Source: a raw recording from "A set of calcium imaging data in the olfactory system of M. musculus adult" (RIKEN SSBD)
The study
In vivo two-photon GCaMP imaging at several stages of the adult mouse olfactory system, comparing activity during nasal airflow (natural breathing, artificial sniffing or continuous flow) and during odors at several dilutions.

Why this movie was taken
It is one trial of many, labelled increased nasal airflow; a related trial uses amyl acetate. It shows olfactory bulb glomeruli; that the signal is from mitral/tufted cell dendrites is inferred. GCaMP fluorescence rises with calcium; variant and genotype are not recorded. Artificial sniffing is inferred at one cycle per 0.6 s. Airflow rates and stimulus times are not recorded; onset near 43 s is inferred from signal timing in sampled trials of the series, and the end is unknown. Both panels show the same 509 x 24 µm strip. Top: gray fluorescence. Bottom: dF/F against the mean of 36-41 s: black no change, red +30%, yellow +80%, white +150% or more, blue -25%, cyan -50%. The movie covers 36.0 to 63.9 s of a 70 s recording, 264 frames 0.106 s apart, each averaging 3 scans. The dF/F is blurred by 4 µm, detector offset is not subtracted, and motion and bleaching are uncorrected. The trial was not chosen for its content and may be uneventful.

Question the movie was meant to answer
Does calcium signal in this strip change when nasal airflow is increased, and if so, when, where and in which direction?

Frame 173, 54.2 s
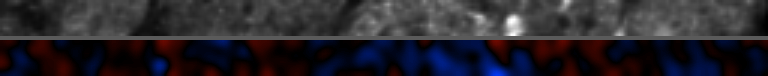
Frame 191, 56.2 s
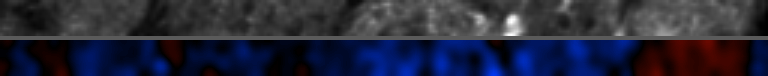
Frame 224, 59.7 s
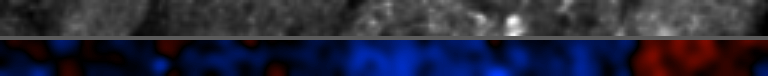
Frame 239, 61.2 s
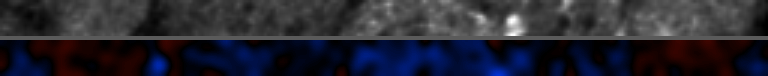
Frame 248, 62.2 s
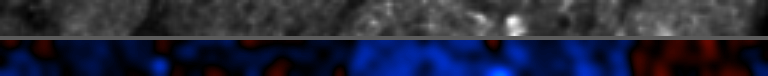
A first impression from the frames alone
Late opposite-sign change: the least sustained onset responder rises at the presumed offset, while the largest onset responder sinks. Seen: the end glomerulus, whose onset rise lasted under half a second, becomes raised from about 55 s and stays so until about 60 s. The neuropil and brightest glomerulus are below baseline at the same time, and the border with the neuropil is sharp (clear at 57.4, 59.0 and 59.9 s). The dimmer glomerulus barely changes. Inference: this may be an off-type response, either rebound or release from inhibition by neighbours that lost tonic airflow drive. A glomerulus could then report both the start and the end of a flow step. The background describes no offset response, and the stimulus end is unrecorded. A tilt of the focal plane could also give opposite signs, but it would need to switch exactly at a glomerular border.

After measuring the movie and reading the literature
One glomerulus brightens as its neighbours dim late
In one recording, about 12.5 seconds after extra air began to flow through a mouse's nose, one smell-processing unit in the brain brightened for roughly seven seconds while its neighbours dimmed, possibly because the extra airflow had stopped.

Mouse olfactory glomeruli respond to air as well as odor. Here nasal airflow was stepped up near 43 s, and the first reader noticed that late in the recording one glomerulus brightened while its neighbours dimmed.

What limits this comes first. It is 1 of about 4 glomeruli in 1 of 1 airflow movies, and 0 of 1 odor movies. There is no airflow log, repeat, second step length or calcium-insensitive channel. And shifts, bright-profile brightness and a focus index, fitted to earlier data, predict about half of the rise (6.4 of 12.2 points). In part this may overcorrect, because the bright profile may carry calcium signal itself.

The observation holds. From the gray images, the end glomerulus averaged +0.3% at 47-51 s and +12.4% at 56-60 s, against other 4-s means of -1.0 to +2.5%. It peaked at +16.6% near 59.4 s and fell back by 62.8 s. Neuropil and bright glomerulus fell to -11.8% and -14.3%. Every column of the end glomerulus rose, none of its neighbours' did, and the sign changed once, near the border.

The first reader presumed an offset; the pixels give some support. From 51.4-55 to 56-60 s the sniff rhythm weakened in 6 of 7 regions, halving in the end glomerulus (5.6 to 2.9%), against 3 of 7 in the odor trial. In that odor trial the dimmer glomerulus dropped 15.9% at 55.4 s. A step of about 12 s ending near 55.4 s is therefore likely, but inferred.

Several measurements go the other way. The end glomerulus began a slow climb near 53 s. It was anticorrelated with the bright profile before and during the step (r = -0.77, -0.66). The left glomerulus's rhythm grew. Onset and offset maps do not match. The sinking also occurs in the odor trial, so it is not special to airflow. That trial is a weak negative control, as shifts explain 80% of the end glomerulus's earlier slow variation there.

I favour a real offset-related rise, partly inflated by movement, at about 48%; tilt alone is about 22% and a chance fluctuation about 20%. Mechanism is untested: rebound, disinhibition and reduced or altered input are not separable.

The nearest opened paper reports OFF responses to odors in juxtaglomerular neurons, with duration controls (PMC3578271). Left as new would be one whole glomerulus rising after an odorless airflow step. The probable source paper was not found and Wu et al. 2017 could not be opened, so novelty is unsettled. It needs repeats with different step lengths and a reference channel.

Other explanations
1. Focal tilt or other out-of-plane movement, alone: about 22% (raised after).
- For: the combined movement predictors foresee +6.4 of +12.2 points; shifts alone +2.3, bright profile alone +5.6. Time courses are mirrored (r = -0.73 with neuropil at 56.5-63.5 s). End-glomerulus image correlation with baseline slips from 0.972 to 0.943. No reference channel.
- Against: 5.8 points remain; sign changes at a glomerular border; shifts change by at most about 0.03 sampling pixels between windows; the focus index alone has no predictive value in this trial (R2 0.00). The bright profile may itself carry calcium signal, so its prediction may overcorrect.

2. Spontaneous or brain-state fluctuation that happens to fall near offset: about 20%.
- For: n = 1; sniff amplitude wanders before the step; in the odor trial the end glomerulus's null steps reach 7.9%.
- Against: the 4-s mean is about five times the largest other one in this trial, and other regions change at about the same time.

3. Delayed response timed from onset, not offset: about 9%. Only one step length exists.

4. Bleaching: about 1% for the rise; it cannot raise signal, but may add to the sink.

On the sink: it also occurs in the odor trial (bright glomerulus -9.8%, neuropil -21 to -28%), so it is a general post-stimulus change or drift, not proof of lost airflow drive.

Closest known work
Nearest, PMC3578271 (opened in part): juxtaglomerular neurons in mouse show OFF calcium responses to the end of an odor, with latency that tracks stimulus duration; inhibited cells and glomeruli also appear. Same: rise at stimulus end, two-photon calcium imaging, glomerular layer. Different: odor, single cells, several durations. Left as new, if real: one whole glomerulus rising after an odorless airflow step, with opposite sign to its neighbours; seen once.
- PMC6397952 (opened in part): mitral/tufted cells signal increases or decreases in odor concentration, compared with retinal ON/OFF. Different: total airflow held constant; spikes.
- PMC3027679 (opened in part): rat mitral/tufted cells under controlled nasal flow, including deodorized air. Different: no glomerular imaging; no offset rise in the passages read.
- PMC8059884 (opened in part): suppressive mitral/tufted calcium signals nearly always accompanied by suppressed glutamate input, which speaks against assuming lateral inhibition. Different: odors.
- PMC7378796 (opened in part): diverse sniff-locking of inputs and outputs; no flow step in the passages read.
- PMC12506969 and PMC13116878, opened in part: airflow sensing in the bulb; airflow-dependent basal glomerular map. No offset rise in the passages read.
- PMC11908152 (opened in part): excited and suppressed mitral/tufted glomeruli with interglomerular inhibition; odors.
- PMC6596515 (Wu et al. 2017, airflow-elicited patterns): could not be opened. It and the Iwata paper are the main unread places where this could already be reported.

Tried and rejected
- Movement as the whole cause: not rejected. In-plane pattern fit explains 5-6%, but a time-course fit on earlier data foresees about half the rise.
- Processing of the raw data: 3-scan averaging at 0.106 s gives about 5.7 samples per sniff, so the sniff fundamental is not aliased into a seconds-long rise; a heartbeat near 9.4 Hz would alias to slow rates but is largely nulled by the averaging (inference). The strip's single optical plane is the real weakness, since z movement cannot be told from signal. Blur could soften a border but not create opposite signs. The excerpt stops at 63.9 s, so full recovery is unseen, and only 36-41 s serves as baseline. Uncorrected detector offset affects dF/F size, not sign.
- Same pixels as the onset rise: not supported (r = -0.20, -0.13). The offset map correlates 0.34-0.36 with the sniff-rhythm map but 0.41-0.47 with plain brightness.
- 'Rise is only the loss of troughs': rejected; around 57-60 s cycle minima (6-10%) and many maxima (up to 24%) exceed step-period values.
- 'The sink is specific to lost airflow drive': rejected; the odor trial sinks too.
- Display scaling, duplicates, saturation: not the cause.
- Positive control: the step statistic finds the visible odor-trial fall of the dimmer glomerulus, -15.9% at 55.41 s against a null maximum of 4.5%.

